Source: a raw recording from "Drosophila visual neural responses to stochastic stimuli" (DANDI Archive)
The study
The authors image neurons of the motion-detection circuit in the optic lobe of living fruit flies by two-photon microscopy during visual stimulation. They alter ion channel expression in single cell types to ask how the timing of excitatory and inhibitory inputs to the direction-selective T4 and T5 cells relates to the speed tuning of motion detection.

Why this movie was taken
It belongs to the recordings of Tm3, an excitatory medulla input to T4. This is a female control fly with no manipulation listed (Tm3_ArcLD); other flies in the set carry RNAi against slowpoke or cacophony in Tm3. One grey panel shows the voltage indicator ArcLight (930 nm excitation), which dims slightly on depolarisation. The session used visual stimuli, but what was shown during this clip is not stored. The clip runs 0 to 59.69 s in 195 frames, each averaging 4 raw frames (about 0.31 s), assuming the stated 13 Hz; a series header says 3 Hz, taken to be an error. Fast signals are blurred and voltage changes may be too small to see. Frames appear already motion-corrected, which can leave black margins and jumps; no bleaching correction was applied by the clip's makers. Contrast is fixed, smoothing is 1 px, scale is unrecorded and orientation may be rotated or mirrored. Horizontal stripes or uniform flicker are probably stray stimulus light.

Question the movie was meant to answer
How does the membrane voltage of unmanipulated Tm3 neurons vary over time during a visual stimulation session, as a baseline for flies with altered channels?

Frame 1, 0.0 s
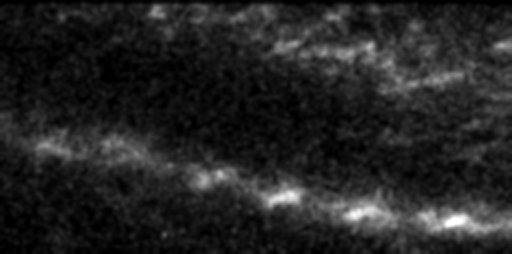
Tm3 cells are columnar neurons of the fly medulla. From other work, each takes input in the outer layers, largely from the glutamatergic lamina cell L1, through collaterals in layers 1 and 5 that reach beyond one column (PMC5435463). Inhibition through glutamate- and GABA-gated chloride channels, spread over several synapses, makes Tm3 depolarise when its patch of the visual world brightens (PMC6845231). Its axon runs inward, arborises in the deep medulla, where it excites T4 dendrites through acetylcholine, and continues to the lobula. How quickly Tm3 voltage rises and decays helps set the timing of the excitation T4 compares with its other inputs. This control fly keeps its normal slowpoke potassium and cacophony calcium channels, giving the reference time course for flies lacking them.

ArcLight sits in the membrane and marks dense neurite. Here it picks out a continuous band of bright, roughly regularly spaced clumps, probably deep-medulla arbors near layers 9–10, though a clump need not be one cell or one column. A fainter, broken band across a dark gap is probably the same population's more distal arbors, perhaps the layer 5 collaterals; the gap would be layers where Tm3 sends little more than thin axons. Layer identity is inferred from this pattern.

The arbors look structurally intact, but one image gives no voltage: brighter clumps may simply hold more membrane or indicator, or lie better in focus. Depolarisation would appear as slight dimming against each arbor's own baseline.

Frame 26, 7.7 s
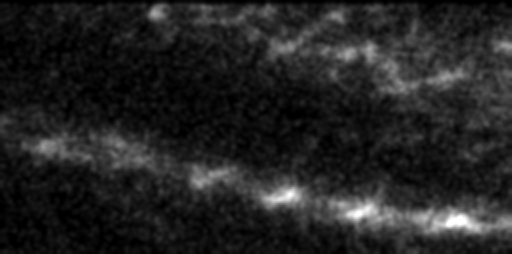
The Tm3 population shows at most a slight shared decline over these 7.7 s. Each deep arbor keeps its place and its brightness relative to its neighbours, and the band as a whole loses about 4% between start and end, with no abrupt dip and no sequence from column to column. A decline this small and gradual could be early bleaching, a small focal drift or a small depolarisation.

The thin distal neurites waver more. One oblique process is clear early, fainter around 3.7 s and clear again by the end. A neurite this fine yields few photons, and its changes from frame to frame are no larger than photon noise, so they say nothing about signalling.

Taken together, the frames also resolve what single frames do not: very thin processes cross the dark gap. One slants from the bright arbor nearest the dim end toward the distal layer, and another curves from the dim-end arbor right across to it. Their course suits Tm3 axons linking the two layers.

This does not mean the cells are silent. Visual responses in these neurons may be only a few percent and brief, so they could be hidden here.

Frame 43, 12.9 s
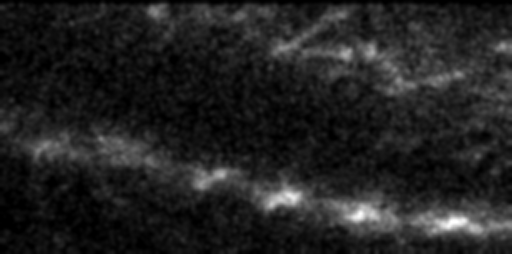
The Tm3 population dims together in this interval. Between about 8.3 and 8.9 s every deep arbor and the distal layer lose light within two or three frames; after a brief, partial rebound they stay lower, with the deep arbors about 3–6% and the distal layer about 7% below the seconds just before. ArcLight would dim like this if the whole population depolarised and stayed depolarised, for example after a lasting change in the stimulus, but a small focal shift or a drop in excitation could also do it. The deeper and more distal membrane dims by different amounts, and no stimulus record is available to decide.

The ranking of the arbors holds, with the same three brightest throughout. Such a stable ranking supports the idea that these differences reflect membrane amount, ArcLight expression or focus rather than columns held at different voltages.

The oblique distal process changes sharpness from frame to frame, as expected from few photons in a thin neurite. Brief, column-specific responses could still be present below this flicker.

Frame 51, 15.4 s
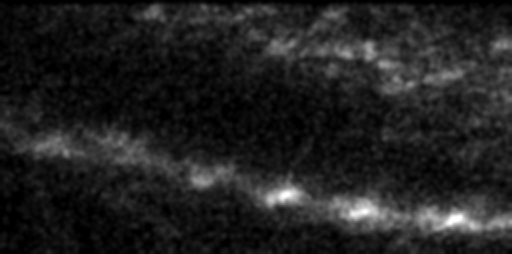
The Tm3 cells hold a steady signal over these 2.5 s, but at the lower level reached after the shared drop near 8.6 s: the deep arbors average about 6% and the distal layer about 8% below the opening seconds. No arbor dims further, and no change spreads along the band. A depolarisation that persisted would look like this, and so would a small focal or optical change.

The oblique distal process and the moderately bright deep arbor flicker in sharpness between frames. The process carries similar light at 13.8, 14.2, 15.1 and 15.4 s, and its flicker is no larger than photon noise predicts, so it needs neither tissue movement nor signalling to explain it.

At 15.4 s a very faint thread rises from the bright arbor nearest the dim end into the gap. It follows the thin process seen in the same place when the opening frames are taken together, so it is a real neurite and probably a Tm3 axon linking the two layers, at the limit of what one frame resolves.

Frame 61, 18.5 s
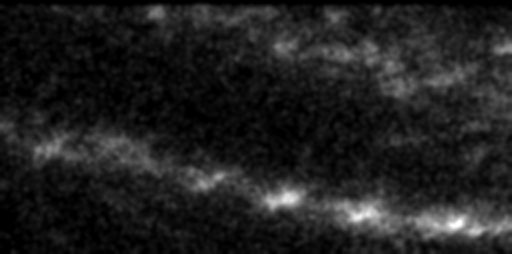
The Tm3 population dims further, slowly and together: over these 3 s the deep arbors lose about 4% and the distal layer about 9%, leaving them roughly 8% and 13% below the opening seconds. Rank and position do not change. A shared slow depolarisation would dim ArcLight this way, but a uniform voltage change should not take twice as much from the distal layer, so a slow drift of the focal plane probably contributes.

The oblique distal process is weak at 16.0 and 16.9 s, distinct at 17.8 s and almost lost at 18.5 s, when much of the distal layer also blurs. Most of this flicker is within photon noise, but at 18.5 s the tissue is visibly displaced, so movement during that frame probably smeared the fine branches.

The thin thread noted at 15.4 s persists in the same place when these frames are averaged, which again supports a real axon. A faint patch between the layers also recurs in place and is probably sparse neurite.

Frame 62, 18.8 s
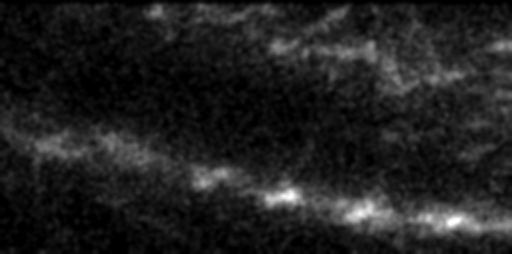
The Tm3 arbors show no voltage change that stands out over this 0.3 s. Instead, the distal neurites come back into view: the oblique process, almost lost at 18.5 s, is again a continuous thread at 18.8 s, and the neighbouring distal branches regain sharp edges. The three brightest deep arbors keep their rank, and the moderately bright one beside them looks slightly fuller.

This quick recovery supports the earlier reading that the distal blur was slight movement through the focal plane. Repolarisation would brighten ArcLight a little, but it would not be expected to restore the shape of several fine branches at once. The deep arbors also sit marginally closer to the distal layer, which fits a small residual tissue shift. A small voltage change could still be hidden beneath it.

The faint patch between the layers persists, making a real sparse neurite or out-of-focus membrane more likely than noise there.

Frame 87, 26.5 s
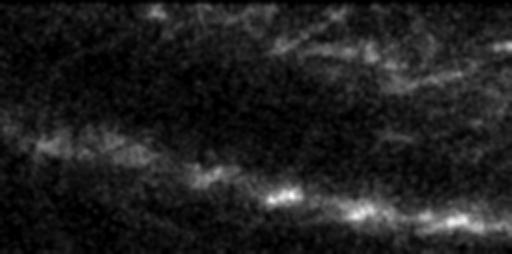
The Tm3 population continues its slow, shared dimming: over these 7.7 s all six deep arbors lose another 7% or so and the distal layer about 6%, ending near 13–14% and 21% below the opening seconds, the lowest level so far. The arbors keep their place and rank and lose no sharpness, so they are not simply blurring. In cultured cells ArcLight falls 30–40% for a 100 mV depolarisation (PMC4242678), so if voltage did all of this, Tm3 would have to sit depolarised by some 40 mV or more for many seconds. That is unlikely for the whole population, and the unequal loss in the two layers also points to a slow focal drift or a change in excitation, perhaps with a smaller voltage change underneath.

The faint patch in the gap persists throughout and at 26.5 s sharpens into a short, thin strand. It has not dimmed with the rest, which a change of light over the whole field would require. It runs roughly parallel to the layers rather than between them, so it is probably a small side branch rather than a length of columnar axon. Its sharpening is not growth, since it was already present in the same place.

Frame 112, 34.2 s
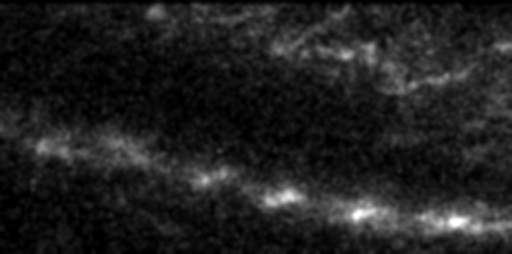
The Tm3 population turns around in this interval. After lying near their lowest level at about 27–28 s, the deep arbors and the distal layer brighten together by roughly 5% of their opening level, reaching about 10% and 16% below it at 34.2 s. Bleaching alone cannot run backwards, so the earlier loss was at least partly reversible: a slow repolarisation, a focal drift reversing, or a change in excitation. The change is smooth and shared, and no column leads clearly enough to call it a wave.

The oblique distal process flickers, carrying about a fifth less light at 27.7–30.2 s than at 31.7–34.2 s, and shows in part at its inner end. That difference is close to the shared change of the distal layer plus noise, so it need not have left the focal plane by itself.

The strand between the layers returns to a diffuse, wavering patch. Its position is steady; its outline in any single frame is limited by photon noise. The thin axon-like thread in the gap remains in place when these frames are averaged.

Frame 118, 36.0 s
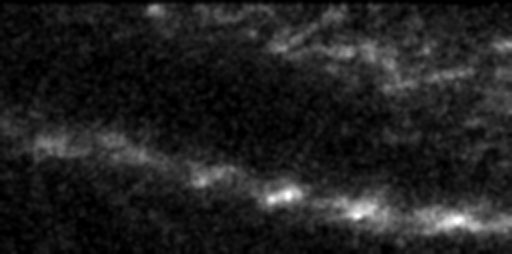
The Tm3 population stays about 9–10% below its opening light level in the deep band, with the distal layer still recovering, from about 16% to 14% below. The recovery is shared and slow; no arbor changes in a way that stands out from noise. One of the three brightest goes from a compact core at 34.2 s to a broader outline by 36.0 s, but its total light does not fall, so this is a change in how few photons draw its shape and not a response. The moderately bright arbor and the dim end look a little softer at 36.0 s, by no more than their usual flicker.

The oblique distal process is faint at 34.8 s and a clearer thread at 36.0 s. Neurites in the two layers fluctuate independently from frame to frame, as photon noise would make them, so the opposite changes need no tilt of the tissue.

The patch between the layers recurs in most frames and is briefly strand-like at 34.8 s, which again favours real membrane of uncertain shape.

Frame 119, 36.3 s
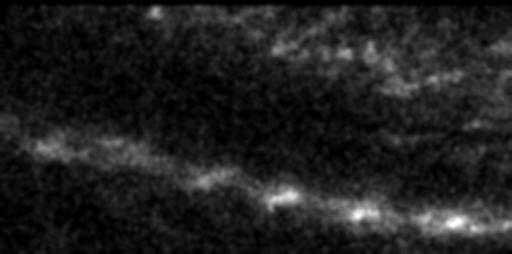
The Tm3 population does not measurably change over this 0.3 s, and the deep arbors remain about 9% below the level of the opening seconds. The three brightest keep their lead over the rest, and the one that had broadened by 36.0 s draws back to a more compact core. That quick reversal supports reading the broadening as noise rather than a voltage response.

The finer neurites are redrawn in opposite directions. The oblique distal process looks more broken than at 36.0 s, although it carries no less light, and the branch beside it breaks into beads, while the patch between the layers sharpens into a thin strand pointing toward a brighter spot at its far end. A shared voltage change should push all the membrane the same way; independent photon noise in thin neurites explains this without any movement.

This strand has now recurred in the same place, so my doubt at 34.2 s about its shape was probably too strong; a thin side branch is again plausible.

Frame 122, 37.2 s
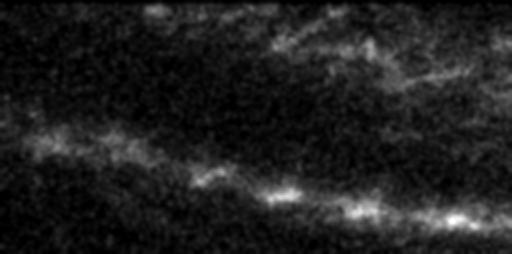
The Tm3 population holds its level over this 0.9 s, still about 9% below the opening seconds in the deep band. The middle of the three brightest arbors loses its compact core, splits into two small peaks at 36.9 s and is broader and slightly softer at 37.2 s. Neither its outline nor its small loss of light exceeds photon noise, so there is no sign of a depolarisation confined to that column.

The fine neurites are redrawn again. The oblique distal process looks like a clearer thread at 37.2 s, though it carries no more light than before, and a neighbouring beaded branch smooths into a continuous line from 36.9 s, while the strand between the layers falls back to a diffuse patch by 36.6 s. The changes do not coincide, as expected of independent noise.

At 36.6 s the thin thread from the bright arbor nearest the dim end shows again in the gap, in the place where averaging has shown it before, so it is probably the axon of a Tm3 cell.

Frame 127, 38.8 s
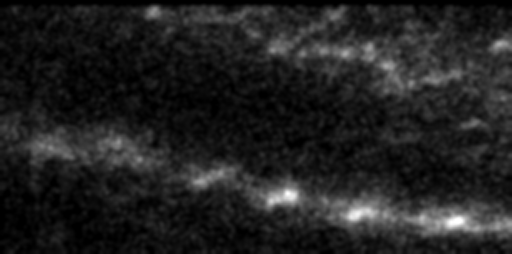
The Tm3 population keeps recovering together: over these 1.6 s the deep arbors regain about 3% and the distal layer about 7%, most of it within flicker but in line with the slow rise since about 28 s. They end about 7–8% and 11% below the opening level. Repolarisation would brighten ArcLight, but the recovery is unequal between layers, so a focal drift reversing remains at least as likely. The middle of the three brightest arbors, which had split and softened at 37.2 s, regains a bright core by 37.5 s and keeps one to 38.8 s; its varying outline is within photon noise.

The oblique distal process and the neighbouring branch are both distinct at 37.8 s, patchier at 38.2 s and partly restored at 38.5 s, again without a trend of their own.

Between the layers, the spot beyond the far end of the faint strand is barely visible at first, distinct from 37.8 s and a short segment at 38.8 s, while the strand itself stays diffuse. Its persistence over four frames favours a real fine neurite.

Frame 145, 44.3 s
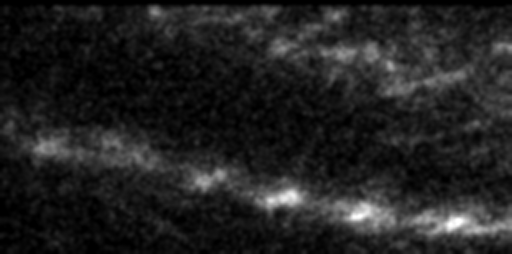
The Tm3 population continues its slow, shared recovery over these 5.5 s: the deep arbors rise from about 7–8% to 4% below their opening level and the distal layer from about 11% to 8% below. Much of the earlier loss has therefore been regained, so bleaching can account for only a small part of it. The three brightest arbors keep their lead. The one farthest from the dim end has a softer core at 41.5 and 43.4 s but is compact again at 44.3 s, a reversible change no larger than earlier flicker.

Fine distal neurites fluctuate in opposite directions. The oblique process is clear at 40.6 s, faint at 42.5 s and patchy at 44.3 s, while the branch bordering the gap becomes a straighter, more continuous thread from 42.5 s. Shared depolarisation should dim both, so independent noise is likelier.

Between the layers, the small spot persists in place with varying sharpness, supporting real membrane. The nearby strand looks bent at 40.6 s but straight or diffuse afterwards. Its position is therefore more reliable than its shape, and the bend is probably noise rather than remodelling.

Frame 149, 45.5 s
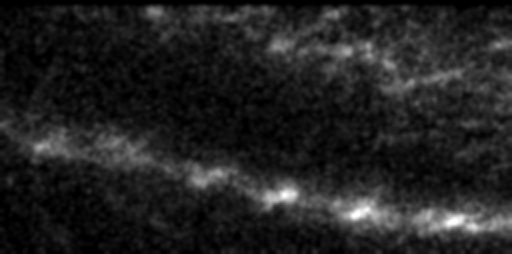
The Tm3 population shows no separable change over these 1.2 s. The slow recovery has brought the deep arbors to about 3–4% and the distal layer to about 7% below their opening level. The middle of the three brightest arbors is softer in outline at 45.2 s and has a bright core again at 45.5 s, but its light does not drop, so this does not count as a response.

The oblique distal process breaks near its middle at 44.9 s and is joined again by 45.5 s. Between the layers, the strand blurs, appears as two beads at 45.2 s, then becomes a faint line, while a second short segment nearer the deep band sharpens at 45.2 s and weakens again. Fine Tm3 membrane probably lies there, with photon noise deciding how much resolves.

At 45.5 s a very faint thread rises into the gap from the dim end of the band. It lies where averaged frames show a thin process curving from the dim-end arbor to the distal layer, so it is probably that columnar axon, too faint to follow along its length in one frame.

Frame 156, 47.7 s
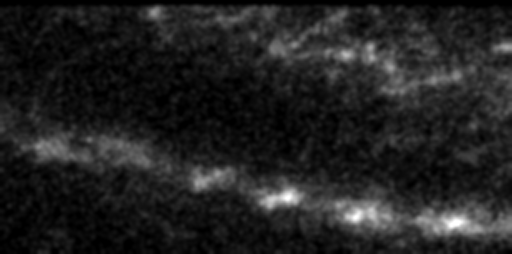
The Tm3 population changes little over these 2.2 s. The deep arbors end about 4–5% below their opening level, a shade lower than at 45.5 s, and the distal layer about 6% below, so the recovery has slowed. The middle of the three brightest arbors still has a compact core at 47.4 s and is broader, with a split peak, at 47.7 s, as it was around 37 s before recovering. Its light is unchanged, so this does not count as a response. The outermost arbor at the dim end loses its small bright core by 47.4–47.7 s without losing light overall, which is noise in a faint arbor.

Between the layers, the strand is a distinct line at 46.2 s and then breaks up, while the spot beyond its end shrinks from 47.1 s. The second segment stays in place as a shapeless patch. Their fixed positions still favour fine membrane near the resolution limit.

The axon at the dim end is not continuous in any one frame, and at 47.7 s only a faint stub lies near its base. Averaged over these frames it is still there, curving across the gap, so its gaps are noise and it has not retracted.

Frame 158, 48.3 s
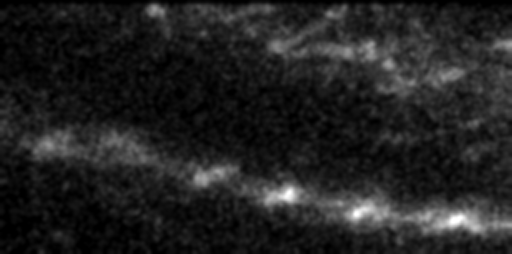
The Tm3 population holds its level over these 0.6 s, about 5% below the opening seconds in the deep band. The moderately bright arbor and the bright one farthest from the dim end lose their crisp cores at 48.0 s and regain them by 48.3 s, but the arbors do not dim together: some carry slightly less light at 48.0 s and others slightly more. A shared depolarisation would push them the same way, so this softening is noise in their outlines. The middle of the three brightest arbors pulls its split peak back into one elongated core, as it did after 37 s.

The oblique distal process, beaded and then faint, is a smooth thread at 48.3 s, while the distal segment nearest the gap broadens into a patch. Between the layers, the strand weakens to a few beads.

At 48.0 s a faint thread slants into the gap near the first bright arbor, the clearest single-frame view of it so far. It follows the process that averaged frames show in this place from the start, so a Tm3 axon is now the best reading.

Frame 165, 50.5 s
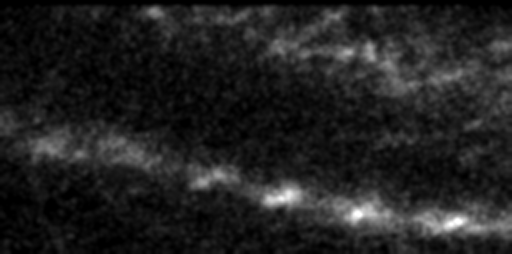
The Tm3 population holds steady over these 2.2 s, about 5% below its opening level in the deep band and 7% in the distal layer, so the slow recovery has nearly levelled off. No dimming travels along the band. The bright arbor farthest from the dim end spreads into a broader, softer shape at 48.9 s, has a compact core at 49.2 s, softens slightly and is compact again at 50.5 s. A response to a stimulus could come and go this fast, but the size matches earlier flicker, so noise remains likelier.

The oblique distal process is weak at 49.5 s but carries its usual light at 49.2 and 49.8 s and a little more at 50.5 s, so its patchiness is noise in a thin neurite. Between the layers, the strand weakens at 49.2–49.8 s and returns as beads in the same place by 50.2–50.5 s, while the spot beyond its end stays visible throughout. That return again favours fixed, fine membrane near the detection limit, probably not neurite growth or retraction.

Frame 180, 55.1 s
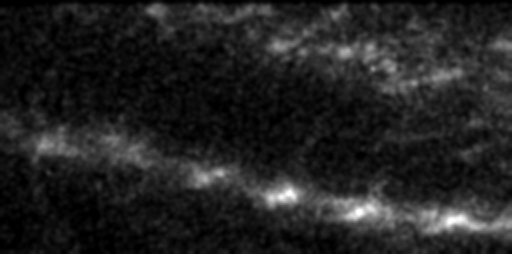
The Tm3 population changes little for another 4.6 s, with the deep arbors about 3% and the distal layer about 5% below their opening level by 55.1 s. The three brightest keep their places and lead, and no dimming spreads between columns. The middle one loses its compact core at 51.1 s and has it back by 52.0 s, which matches earlier flicker. Most arbors have regained nearly all they lost, but the one farthest from the dim end remains 7–8% down, which leaves room for some bleaching or a slight change in focus there.

A short spur stands on the gap side of that middle arbor, hinted at by 54.2 s and clearer, perhaps forked, at 55.1 s. It was already there in the first frame and at 15.1 s, so it is a fixed piece of membrane, probably a fine arbor branch or the base of an axon, and not new growth. The fork may be noise.

The oblique distal process is weak at 52.0 s, distinct at 53.5 s and beaded at 55.1 s. Between the layers, the strand alternates between beads, a diffuse patch and, at 52.0 and 55.1 s, a thin line in the same place, again favouring a fixed, fine neurite.

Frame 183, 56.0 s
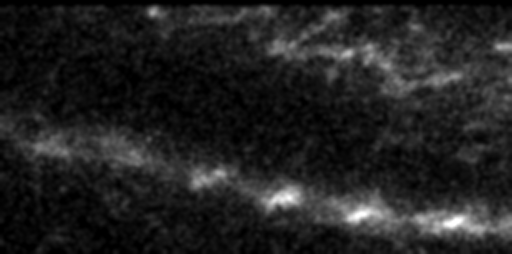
The Tm3 population holds its level over these 0.9 s, about 3% below the opening seconds in the deep band. The three brightest deep arbors keep their lead and compact cores, and although the dim-end arbors look softer at 55.4 s and again at 56.0 s, they waver no more than before, so no further shared depolarisation is visible.

The spur on the middle arbor is nearly lost at 55.4 s, is only haze at 55.7 s and is a short, blunt peak at 56.0 s. It has occupied this place since the start, so it is real membrane sampled with few photons, probably a fine arbor branch or axon base. The fork was probably noise, and nothing visible links the spur to the distal layer.

Distal neurites resolve better: the oblique process is a continuous thread by 55.4 s, and the beaded branches beside it join into a nearly unbroken line by 56.0 s. Meanwhile the strand between the layers breaks into patches. These opposite changes suggest independent noise rather than a shared voltage change.

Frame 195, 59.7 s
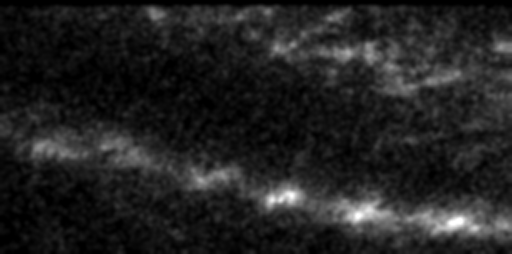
The Tm3 population stays near 3% below its opening level until about 58.5 s, then dims together for a moment: by 59.4 s the deep arbors have lost roughly 7–9% more, and by 59.7 s they are back, while the distal layer stays slightly low. This is well above frame-to-frame noise and the arbors do not blur, so a brief shared depolarisation is possible. A flicker of the excitation or a small focal step would look the same, and it happens once. The middle bright arbor splits into softer peaks around 57.2–57.8 s and regains a bright core by 58.5 s, within noise.

Between the layers, the strand is a diffuse patch until 57.8 s, then beads, and a thin line at 59.7 s, again favouring fixed, fine membrane. A faint thread near the first bright arbor at 59.7 s matches the one at 48.0 s and is probably a Tm3 axon.

Over the minute, these control Tm3 cells do not show a flat baseline. They dim together by about 13% in the deep band and 20% distally until about 27 s, and mostly recover. Voltage, focus and excitation cannot be separated here, and responses of a few percent would require measuring each arbor and averaging across stimulus repeats.

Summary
Tm3 neurons depolarise when their patch of the visual world brightens and pass excitation to T4 dendrites in the deep medulla. ArcLight in their membranes should dim slightly as they depolarise. Through the minute, a row of about six arbors, probably in medulla layers 9–10, held position, and the same three stayed brightest. Their light was not flat. All arbors and the distal layer stepped down together near 8.6 s (3–6% in the arbors, 7% distally) and dimmed slowly to a minimum at about 27 s, some 13% below the opening seconds in the arbors and 20% distally. They then recovered to within about 3–5% by 45–58 s, apart from a brief shared dip at 59.4 s. The arbors stayed sharp throughout. Briefer changes, such as the middle arbor splitting at 36.9 s or the oblique process fading and returning, were no larger than photon noise, except at 18.5 s, when the tissue moved. Averaging frames reveals thin processes crossing the dark gap, in place throughout, one of them running from a dim-end arbor to the distal layer. No growth or retraction was visible.

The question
Partly. The movie shows a baseline that drifts slowly and reversibly, so it cannot be taken as constant when compared with slowpoke or cacophony knockdown. It does not show that the drift is voltage. In cultured cells ArcLight loses 30–40% for 100 mV (PMC4242678), so the whole dip would need some 40 mV of depolarisation held for many seconds. The distal layer lost more than the arbors, and a strand between the layers did not dim, which a uniform voltage or light change would not produce if it too is Tm3 membrane. A slow focal drift is therefore probably involved, but a smaller sustained depolarisation, pH or excitation change is not excluded. Fast responses remain unresolved: each frame averages about 0.31 s, the stimulus is unknown, and a single dip lasting about 1.2 s would usually be noticed only if it reached about 4% across the row or 5–7% in one arbor. Stimulus-aligned traces averaged over repeats are needed.

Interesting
First, the step near 8.6 s and the dip at 59.4 s are abrupt and shared by all six arbors. They could be responses of the whole population to a wide-field stimulus. My confidence is low: each happens once, and an optical flicker or focal step would look the same. The stimulus log, or a voltage-insensitive marker in the same cells, would test it.

Second, thin processes cross the gap at fixed places, and others leave the far side of the deep band near its dim end. I am confident that they are real neurites and fairly confident that they are Tm3 axons joining distal arbors to deep ones and continuing toward the lobula. Tracing one labelled cell through depth would settle it.

Third, a fine strand lies in the gap, roughly parallel to the layers (26.5, 36.3, 46.2, 59.7 s). It could be a Tm3 side branch, such as part of the wide layer 5 collaterals described by electron microscopy (PMC5435463), or off-target expression. Its membrane is certain, its identity is not. A neuropil counterstain and a z-stack would tell.

Fourth, the arbors get brighter along the row, although the two dimmest are about equal, and this order is stable. Expression, focal tilt or the uneven, multicolumnar spacing of Tm3 could explain it. A z-stack would test tilt.

